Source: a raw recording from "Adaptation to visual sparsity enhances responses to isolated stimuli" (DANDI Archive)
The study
The authors use two-photon microscopy to image genetically targeted motion-vision neurons in the optic lobe of living, head-fixed Drosophila viewing light and dark patterns. They ask whether and how these neurons adapt to stimulus sparsity, that is, whether contrast changes are rare and isolated or dense.

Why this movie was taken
It is one of many recordings, from different flies and cell types, made to measure visual responses; it was not chosen for what it shows. A female, 2-7 days old (w-/+; GACh3.0/+; R19F01/+), expresses the sensor GRAB-ACh3.0 in Mi1, ON-pathway medulla cells; brighter means more extracellular acetylcholine at the cells. Top: fluorescence. Bottom: difference from each pixel's median in the clip (grey none, white brighter, black dimmer). One optical plane, first 59.62 s of a 15 min recording; 156 frames, each averaging 5 raw frames, about 0.38 s apart at the stated 13 frames/s (the file also gives a conflicting 3). Background-subtracted and smoothed, more strongly below; motion and bleaching not further corrected. Stimulus identity and times, scale and orientation are not recorded. Speckle is photon noise; paired black and white edges may be motion, faint stripes stray stimulus light.

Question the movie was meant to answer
Does the acetylcholine signal at Mi1 cells change during visual stimulation, and if so when and where in the field?

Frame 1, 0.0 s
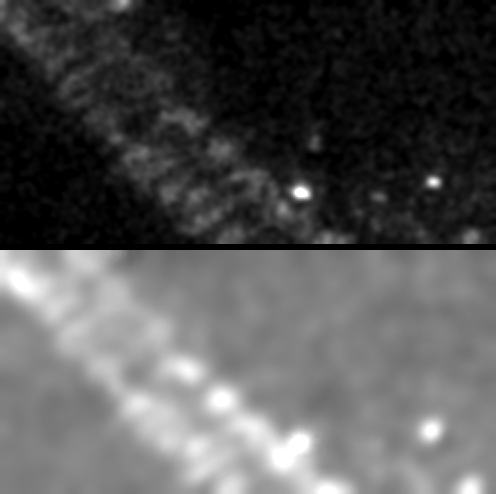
Mi1 neurons are columnar cells, one per medulla column, so a row of them samples neighbouring points in visual space. Other work shows that photoreceptors drive L1, whose glutamate inhibits Mi1. When light increases, L1 releases less, Mi1 depolarises and releases acetylcholine onto partners such as the direction-selective T4 cells. GRAB-ACh3.0, a muscarinic-receptor-based sensor on Mi1 membranes, reports transmitter arriving there, whether from Mi1 itself or from other cholinergic neurons nearby. The experiment asks whether this signal follows contrast changes and adapts to how densely they occur.

Here the Mi1 arbors form an oblique band of neuropil, with patchier, brighter margins linked by fainter strands. The margins are probably separate arbor layers, but their identity is uncertain. Compact bright spots beyond the band could be neurites, somata or autofluorescent material.

Sensor fluorescence starts above its clip median along nearly the whole band, most strongly in beads on one margin, while the surrounding tissue stays near zero. This could mean high acetylcholine across many columns, perhaps an early visual response. However, isolated spots outside the band are also elevated, so unbleached sensor or a slightly different focal position could contribute. One frame cannot separate these.

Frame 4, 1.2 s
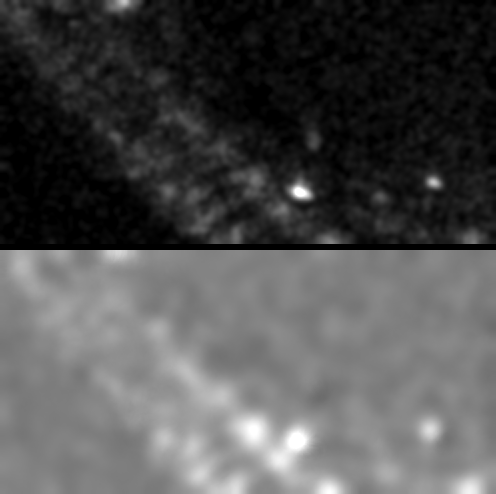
Acetylcholine around the Mi1 arbors is probably falling from an early peak, as release slows and acetylcholinesterase clears what remains. The sensor signal stays high, perhaps slightly fuller, at 0.4 s, then drops clearly by 0.8 s and further by 1.2 s, from about 85% to about 40% above the band's usual brightness. Both margins and the tissue between them dim, so the drop spans many columns and probably both arbor layers. It is uneven, however: the stretch toward one end of the band is already only slightly above its clip median, while beads toward the other end, near the compact bright spot, stay well above it.

A uniform bleaching of sensor would not empty one end of the band sooner than the other, which favours the transmitter reading. The compact spots are a poor control here: the remote one also loses brightness, and the brightest is too bright to show a loss. Part of the decline may therefore be bleaching or a settling focus. Columns viewing different parts of the stimulus could produce the unevenness, but so could slight tissue tilt. Without stimulus times, this cannot be called an OFF response or adaptation.

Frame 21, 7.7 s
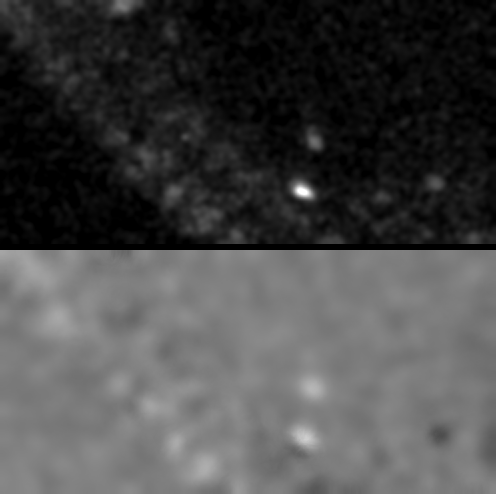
Acetylcholine around the Mi1 arbors probably returns close to baseline and then rises in two brief, widespread episodes. The band is only slightly above its clip median from about 2 s to 3.5 s, with the stretch beside the brightest compact spot the last to fall. At 4.2 s the sensor jumps along the whole band in a single frame, to about 60% above its usual brightness, most strongly beside that spot and in both probable layers. By 4.6 s it has lost most of this, and the facing margin (the one nearer the compact spots) is at baseline by 5.0 s while the opposite margin stays slightly raised. A second, weaker episode starts beside the brightest spot at 6.2 s, fills the band at 6.5–6.9 s and has largely gone by 7.3–7.7 s.

Bleaching cannot produce these recoveries, so they support renewed cholinergic release, from Mi1 or its neighbours, followed by clearance within about a second. A shared visual drive could recruit many columns together, but without stimulus times that remains a guess.

The tissue also shifts slightly, and the compact spots gain dark edges or dim. The weak excess on the opposite margin is present both before and after the second episode, so it may reflect focus or slow bleaching rather than lingering transmitter.

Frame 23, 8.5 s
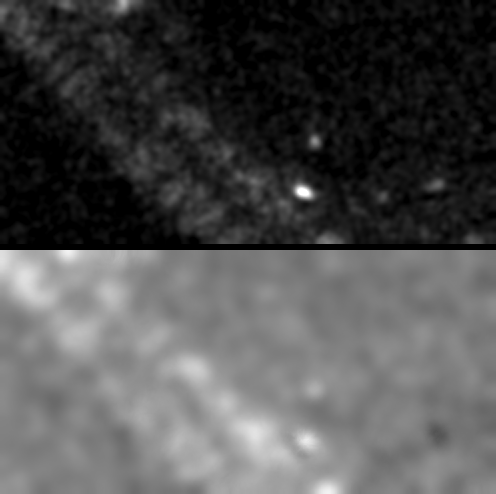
Acetylcholine around the Mi1 arbors is probably rising again, about two seconds after the 6.5 s episode. At 8.1 s the sensor brightens first in the stretch next to the brightest compact spot, mostly on the margin facing the spots. By 8.5 s the excess runs along much of that margin and is also strong at the far end of the band, while the opposite margin gains less. The smaller compact spot above weakens and the remote one stays below its median, so a general gain in light does not explain the rise.

The staggered onset could mean that columns viewing different parts of the scene are driven at different moments, but two frames cannot establish a travelling response. The stronger margin may be a layer with more cholinergic release or more sensor; a focal shift could contribute, since the spots still change shape. Recurrence makes repeated visual drive plausible, though spontaneous activity remains possible.

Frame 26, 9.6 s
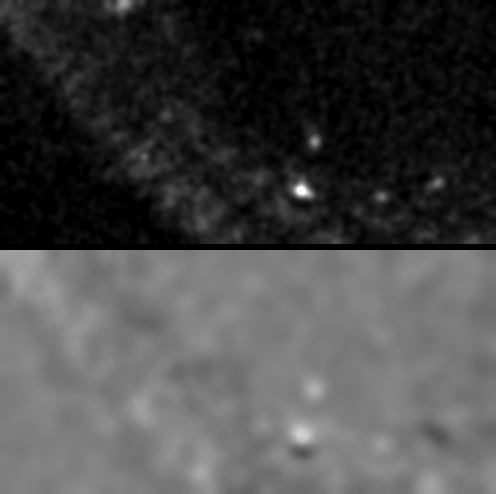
Acetylcholine around the Mi1 arbors probably peaks and is then cleared, completing another brief, widespread episode, the third since 4.2 s. At 8.8 s the sensor is bright along the margin facing the compact spots and at the far end, and the opposite margin beside the spot and a strand crossing between the two now rise as well, so the late phase recruits both probable layers. By 9.2 s most of the excess has gone, and by 9.6 s the band is near its clip median.

The facing margin loses about four-fifths of its excess within one frame, so release must have stopped abruptly, with acetylcholinesterase probably removing the rest. The sensor's own unbinding sets a limit, so true clearance may be faster than it looks. The facing margin, which led the rise, dips slightly below median in places, while weak patches remain on the opposite margin. That margin was equally raised before the episode, so the patches look like a standing offset from focus or slow bleaching rather than slow clearance. The brightest compact spot stays elevated, with a dark edge that suggests tissue movement, so a general loss of light is unlikely. A repeated visual drive still fits, unproven.

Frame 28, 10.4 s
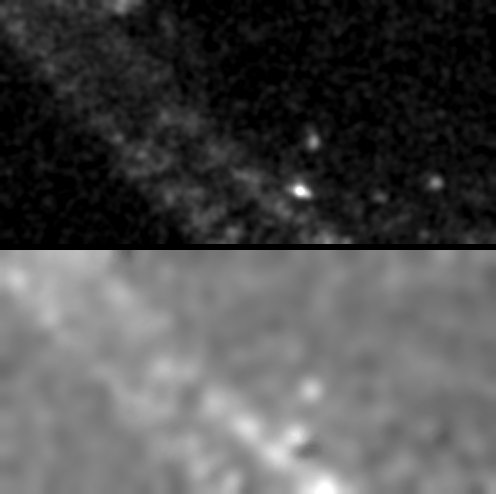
Acetylcholine around the Mi1 arbors is probably rising for a fourth time since 4.2 s, less than a second after the last episode was cleared. The sensor shows only a faint, patchy gain at 10.0 s. By 10.4 s a chain of beads along the margin facing the compact spots, which had dipped slightly below median, is well above it. The excess is greatest where the band passes the brightest spot and just beyond; the far end and opposite margin gain less. The beads may be neighbouring columns, but the scale is unknown.

The same margin leads again, making a layer with stronger release or more sensor more plausible than chance focus. The spots do not brighten together, and the brightest keeps its dark edge, so added light is unlikely, though movement may contribute nearby.

Episodes centred near 4.3, 6.7, 8.6 and now about 10.6 s suggest a roughly two-second rhythm. Spontaneous release in one fly could in principle do this, but other flies recorded in the same way show episodes within about half a second of each of these times, so a shared visual stimulus is the more likely driver. The leading stretch again lies beside the brightest spot.

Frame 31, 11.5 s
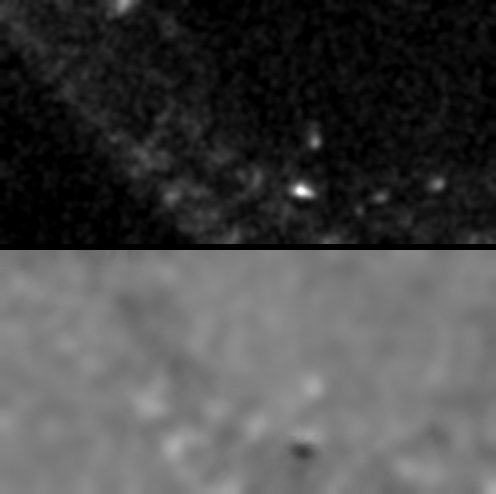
Acetylcholine around the Mi1 arbors probably completes a fourth brief episode, again spreading before it is cleared. At 10.8 s the sensor stays high on the margin facing the compact spots, while both margins at the far end, and a strand between the margins in mid-band, rise further. By 11.2 s the leading stretch near the brightest spot has lost most of its excess while a weak one persists at the far end. By 11.5 s most of the band is near its clip median.

The stretch near the brightest spot led at 6.2 and 8.1 s too, so the order may be real: a stimulus reaching the columns' visual fields in turn, or columns with different latencies. The lead is only about a tenth of a second, less than one frame, so a travelling response is not established.

As at 9.6 s, the facing margin dips slightly below median while patches remain opposite. The opposite margin was raised by a similar small amount before this episode as well, which favours a slowly falling offset there, from focus or bleaching, over slower clearance. The brightest spot's deepened dark edge keeps tissue movement possible.

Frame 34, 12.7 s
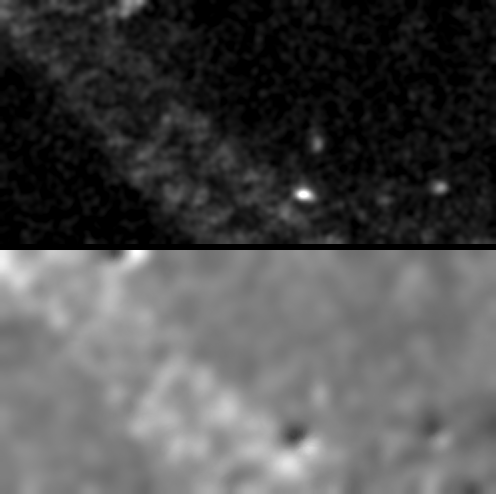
Acetylcholine around the Mi1 arbors probably rises for a fifth time, after the fourth episode clears fully. The band is near its clip median by 11.9 s. At 12.3 s the sensor brightens sharply on the margin facing the compact spots, most where the band passes the brightest one, with weaker gains elsewhere. By 12.7 s that peak has softened, while the excess spreads through a mid-band strand toward the opposite margin and strengthens at the far end.

This episode comes about two seconds after the last, as the rhythm predicted, so a repeated visual drive is now more likely than irregular spontaneous release. The same stretch leads as at 6.2, 8.1 and 10.4 s, favouring a consistent difference in timing between columns, from stimulus position or latency, but not proving a travelling response.

The compact spots show paired dark and bright edges at 12.7 s, so the tissue has shifted and some of the fine pattern may be displacement. Shifts of this size would change the band's overall brightness by at most a few per cent, far less than the gain of more than a third seen here.

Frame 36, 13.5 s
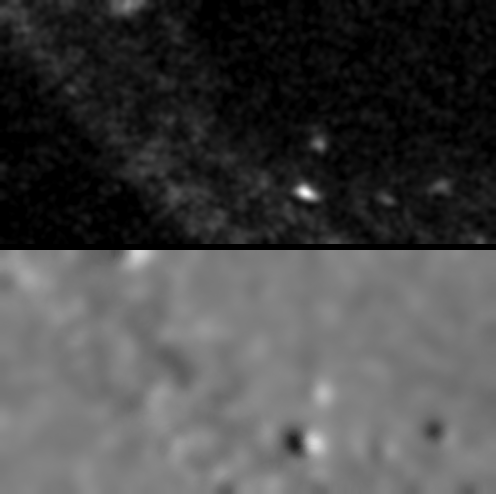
Acetylcholine around the Mi1 arbors is probably cleared again, ending the fifth episode about a second after it began. At 13.1 s the sensor has dimmed along much of the band, but it stays raised in beads on the margin facing the compact spots, at the far end, and in the mid-band strand. That strand joins the two margins, as a Mi1 axon linking arbor layers within one column would, though its identity is unproven. By 13.5 s strand and beads have faded. The facing margin again dips slightly below median in mid-band, while only weak patches remain opposite and at the far end. This difference between the margins has shrunk from episode to episode, as a slow drift would, so it is weak evidence for slower clearance in one layer.

The brightest compact spot's paired edges strengthen at 13.1 s and persist at 13.5 s, so the tissue stays displaced while the band's signal collapses. Displacement alone therefore poorly explains the episode, though it may shape the residual dips and patches. Whether successive responses adapt remains unclear.

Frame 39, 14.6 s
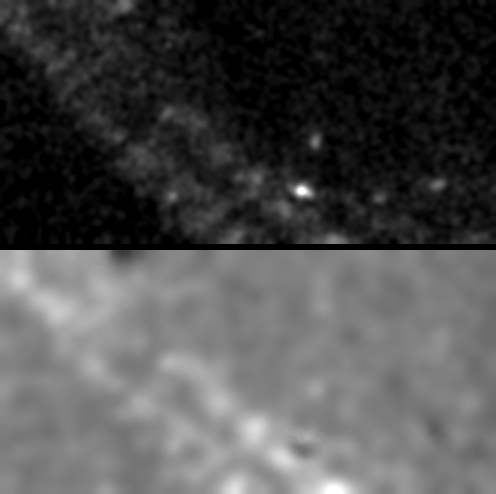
Acetylcholine around the Mi1 arbors is probably rising for a sixth time, after a pause at baseline. The sensor is near its clip median along most of the band at 13.8 s. By 14.2 s it brightens along the margin facing the compact spots, most beside the brightest one, with a weaker gain at the far end. By 14.6 s that margin has become a chain of bright beads extending past the spot, the far end is much stronger, and the opposite margin has risen modestly, with a dimmer gap between them that fits two arbor layers.

The onset again comes about two seconds after the last and starts in the same stretch, strengthening the case for repeated visual drive and a consistent lead there. The brightest spot's paired edges had nearly vanished by 13.8 s and stay small as the band brightens, so displacement explains this rise poorly. The episodes do not weaken steadily: after the strong one at 4.2 s, the later peaks all lie within a narrow range and this one is about as large as the fourth. Steady fading over the repeats is therefore not evident, although a test of adaptation needs the stimulus times.

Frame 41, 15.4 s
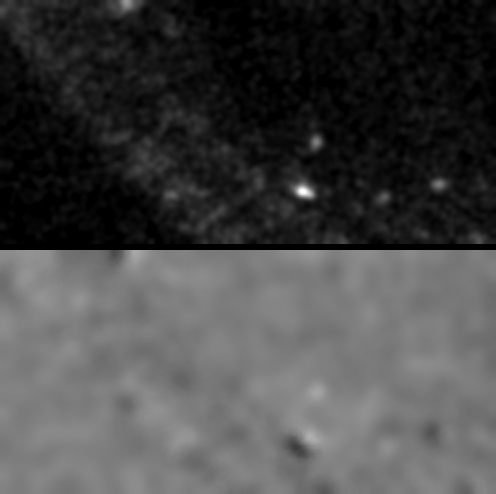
Acetylcholine around the Mi1 arbors is probably cleared for a sixth time, again unevenly. At 15.0 s the sensor has lost much of its excess on the margin facing the compact spots, especially beside and beyond the brightest one, where it had been strongest. The opposite margin falls less, and the far end stays raised. By 15.4 s nearly the whole band is close to its clip median, with slight dips on the facing margin.

Across the episodes since 4.2 s the opposite margin tends to trail the facing one, but only by about a tenth of a second, less than one frame. A slightly later signal in that probable layer is possible, whether from later release or slower clearance; the small residue left there after each episode is not good evidence, because it was present before the episodes too. The episode lasted about 1.2 s, like the one before, suggesting a stereotyped drive, although sensor kinetics partly set that duration.

The compact spots stay bright while the band dims, so lost light is not the cause. The brightest spot's paired edges change orientation, showing renewed tissue movement, which may shape the small residual dips.

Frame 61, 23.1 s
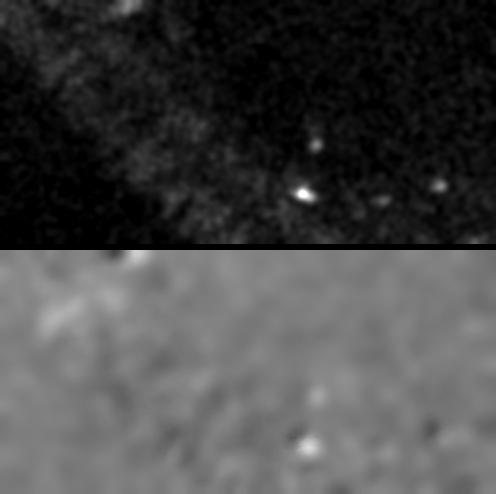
Acetylcholine around the Mi1 arbors probably rises for a seventh time, on schedule, and then the regular rhythm stops. At 16.2 s the sensor brightens beside the brightest compact spot, mainly on the facing margin; by 16.5–16.9 s the excess covers nearly the whole band and is strongest at the far end, while the stretch beside the spot is already fading. By 17.3 s the band is at its clip median. No band-wide episode follows through 23.1 s, though the rhythm predicts three, near 18.7, 20.7 and 22.7 s. In other flies recorded the same way the two-second rhythm also ends after about 16.5 s, so the visual drive probably stopped or changed, rather than these synapses adapting.

From mid-band to the spot end the signal then lies slightly below median, on both margins. From about 21 s a patch toward the far end slowly brightens, by 23.1 s reaching from the opposite margin into the band. It is much slower than the earlier episodes and could be sustained release in a few columns, but the compact spots' paired edges leave movement possible.

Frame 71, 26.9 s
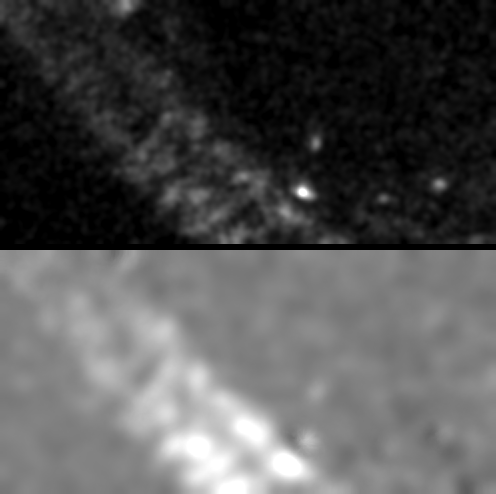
Acetylcholine around the Mi1 arbors probably surges again after a quiet stretch, now in both probable layers together. The sensor stays near its clip median over most of the band through 26.2 s. At 26.5 s it rises patchily, at the very far end and from mid-band to the end near the brightest compact spot, on the opposite margin at least as much as on the facing one. By 26.9 s both margins and the strands between them are bright, most intensely near the spot and progressively less toward the far end, whose tip is already fading. The whole band is then about 70% above its usual brightness. That spot's paired edges are small, so movement explains little of this surge. Other flies recorded in the same way surge within half a second or so of this moment, so a resumed visual drive is far more likely than spontaneous release.

The far-end patch remains until 25.0 s and fades by 26.2 s, outlasting the earlier episodes, so a lingering tail now looks less likely. It persists while the spot's edges reverse, which argues against simple sideways displacement. Sustained local release is possible, but mid-band dips at 23.8–24.2 s leave tissue tilt plausible.

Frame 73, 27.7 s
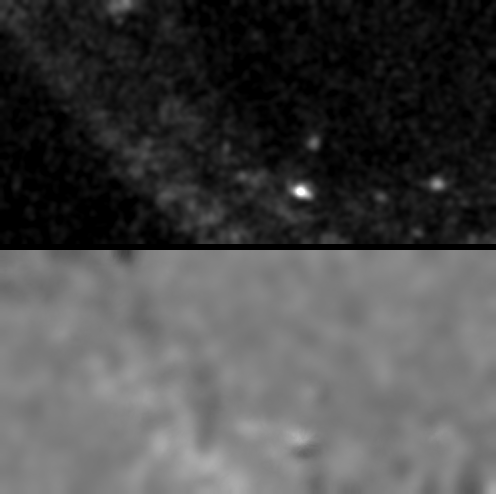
Acetylcholine around the Mi1 arbors is probably cleared within about 0.8 s, ending the strong episode as quickly as the weaker ones. By 27.3 s the sensor has lost most of its excess along much of the band. What remains is strongest on the margin facing the compact spots, beside the brightest one, and on the opposite margin at the same end. The far end, only modestly raised at 26.9 s, is almost at its clip median. By 27.7 s only faint patches persist, mainly on the opposite margin.

The stretch beside the brightest spot led and often emptied early in the rhythmic episodes, but now it peaks and holds last. Along the facing margin the signal is centred about 0.4 s later at the spot end than at the far end, so this surge probably ran in the reverse direction, from the far end toward the spot. The drive may have reached the columns in a different order, as a stimulus moving the other way would. The larger signal beside the spot could also take longer to decay, but that would not explain why the far tip peaked first.

The compact spots stay bright, so lost light does not explain the fall. The brightest spot's renewed paired edges show movement at 27.7 s, which may shape the mid-band dip.

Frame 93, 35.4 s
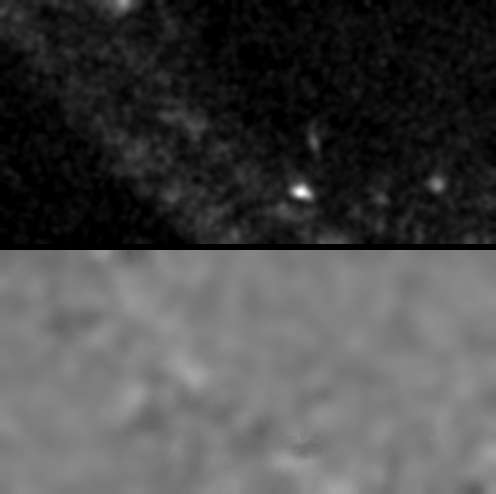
Acetylcholine around the Mi1 arbors probably stays near baseline for most of this interval, with no band-wide episode like the one at 26.9 s. The last residue clears by 28.8 s, and from then on the sensor stays close to its clip median along the whole band through 34.2 s, continuously, so neither the earlier two-second rhythm nor an isolated episode of the same strength occurs. A pause or change in visual drive is the likeliest reason; silencing by adaptation is possible but less economical.

A thin dip along the opposite margin at 30.4 s comes with dark edges on the compact spots, so tissue displacement explains it as well as less acetylcholine.

From about 33.5 s the facing margin is slightly raised just past the brightest spot, and at 35.4 s a small mid-band patch brightens on the same margin, with a fainter one opposite. It could be release in a few columns or the start of an episode, but it is weak, and the smaller spot stretches into a streak, so movement remains possible.

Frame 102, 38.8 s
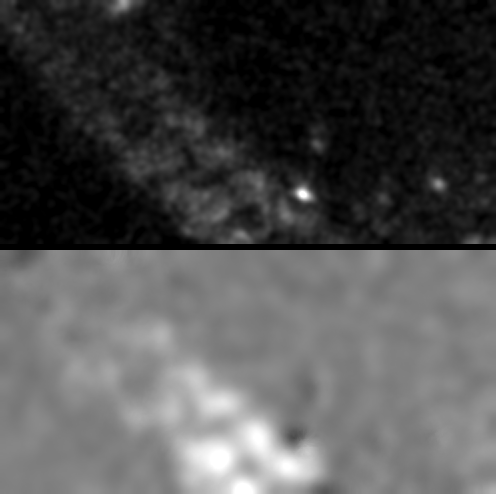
Acetylcholine around the Mi1 arbors probably builds weakly in one layer, recedes, and then surges in both. The mid-band patch seen at 35.4 s is joined by a thin chain along the margin facing the compact spots, which strengthens over about two seconds and shifts toward the brightest spot, where it is strongest at 37.3 s. The opposite margin and the far end stay near their clip median. The chain has mostly faded by 38.5 s. This slow, one-layer rise could be low-level release, perhaps from partial visual drive. By 38.8 s, a single frame later, both margins and the strands between them are bright beside the brightest spot, grading to little change at the far end.

That spot's dark edge appears by 36.2 s and remains throughout, so tissue displacement may contribute to the weak phase but poorly explains the sudden surge. The gradient at 38.8 s resembles that at 26.9 s, so the same columns are driven strongly again. Other flies recorded in the same way surge at almost the same moment, and one shows a similar slow build-up first, which favours a visual cause for both phases. Strong signalling after the quiet stretch also argues against lasting silencing by adaptation.

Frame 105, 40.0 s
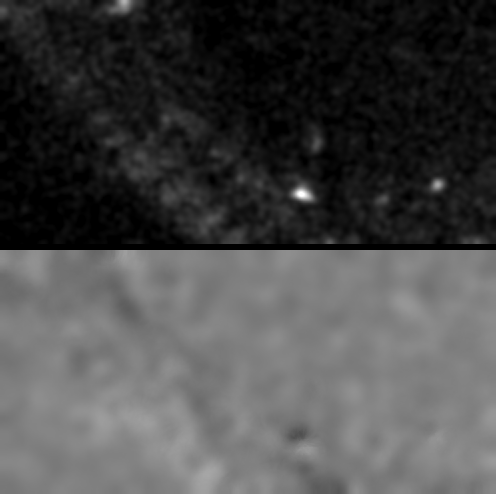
Acetylcholine around the Mi1 arbors probably spreads to more columns as the first ones pass their peak, and is then cleared within about 0.8 s. By 39.2 s the sensor has dimmed somewhat on the facing margin beside the brightest compact spot. Meanwhile the opposite margin brightens, both there and through mid-band, and a weaker gain reaches the far end in both probable layers. The spot's paired edges have almost vanished by then, so displacement poorly explains the spread. Along the facing margin the signal is centred about 0.3 s later at the far end than beside the spot, so the activity again runs from the spot toward the far end, as in the rhythmic episodes. The surge at 26.5–27.3 s ran the other way. An order that can reverse is not a fixed difference in column latency; a stimulus moving across the visual field, first one way and then the other, fits better.

By 39.6 s only weak patches remain, mostly opposite, and by 40.0 s the band is near its clip median. The opposite margin empties slightly later, as before. However, the spot's edges reverse between these last two moments, so tissue movement could contribute to the residue and to the thin dips on the facing margin.

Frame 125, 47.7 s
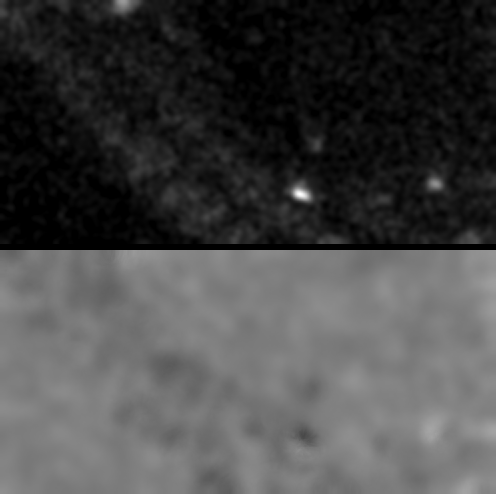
Acetylcholine around the Mi1 arbors probably stays near or slightly below its usual baseline until a brief wave of release crosses the band at 45.0–46.5 s. The faint residue on the opposite margin is gone by 42.7 s, and the sensor then shows mainly small, shifting dips. At 45.0 s a weak patch brightens beside the brightest compact spot. At 45.4 s both margins are strongly raised from there to mid-band; at 45.8 s the spot end is back at baseline and the peak lies in mid-band, across the full band width; by 46.2 s only the far end is raised, and by 46.5 s the wave has gone. The peak thus crosses the visible band in about 0.8 s, in the same direction as at 38.8–39.2 s.

Because Mi1 columns map neighbouring points in visual space, a front that moves from column to column is what an edge or bar crossing the visual field would produce. Another fly recorded in the same way shows a wave in the same direction within the same second or so, which makes a visual stimulus much more likely than spontaneous release. Tissue displacement cannot make a broad gain travel along the band.

From 46.9 to 47.7 s shallow dips are scattered through mid-band and both margins. Less background release could cause them, as could slow bleaching or a changed focal plane.

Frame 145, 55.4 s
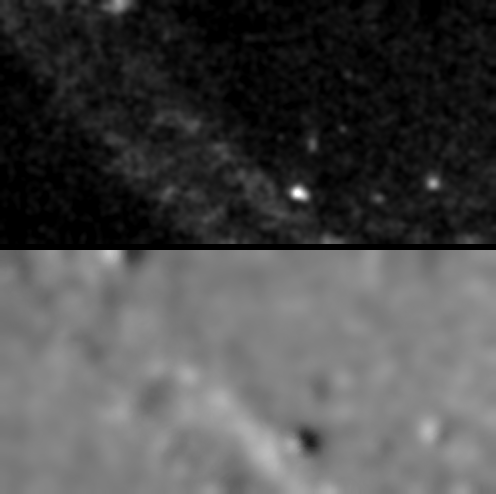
Acetylcholine around the Mi1 arbors probably rises again after a quiet stretch of about six seconds, but only locally and mainly in one layer. The sensor stays near or slightly below its clip median from 46.9 to 52.7 s, with no episode. From 53.1 s the facing margin builds up smoothly just beyond the brightest compact spot, peaking at 54.2 s, with a faint chain farther along. Over the next second that end dims while the raised stretch extends to mid-band, where it holds until 55.4 s; the opposite margin barely changes.

This is one continuous, slow event, not two separate releases. It resembles the weak build-up over 35.4–38.1 s: the same margin, mainly the same stretch, two seconds or more in duration. A slow or partial visual drive confined to one arbor layer, or sustained release from other cholinergic neurons that reach that layer, could produce both.

Displacement is evident in the spot's paired edges at 55.4 s. Yet similarly strong edges at 48.8 s came without a comparable rise, so movement alone is a poor explanation, though it may shape the mid-band dip. The recovery also makes bleaching an unlikely sole cause of the preceding low baseline.

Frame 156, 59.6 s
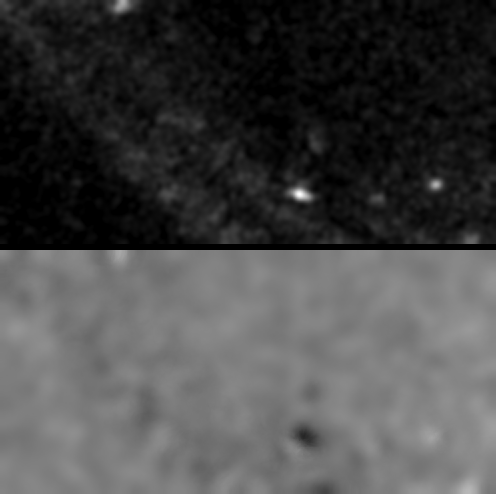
Acetylcholine around the Mi1 arbors probably rises as a wave that crosses the band from the far end to the brightest compact spot, then clears. The one-layer signal beside the spot has gone by 55.8 s, when the far tip begins to brighten. At 56.2 s the sensor is raised across the full band width from the far end to mid-band; at 56.5 s the far end is back at baseline and the peak is in mid-band in both margins; at 56.9 s the peak is beside the spot, and by 57.3 s only a weak trace remains there. The peak takes about 0.8 s to cross, as at 45.4–46.2 s, but in the opposite direction and growing as it goes.

A front that moves through neighbouring columns at similar speed in either direction fits edges or bars moving first one way and then the other across the visual field, and does not fit a fixed order of column latencies. Another fly recorded in the same way shows a wave in this direction at almost the same time, which supports visual drive.

Bleaching or lost light could not travel like this, and the spot's small displacement poorly explains such broad gains. By 57.7 s the wave has gone, and the band stays near or slightly below its median to 59.6 s. Adaptation is not established.

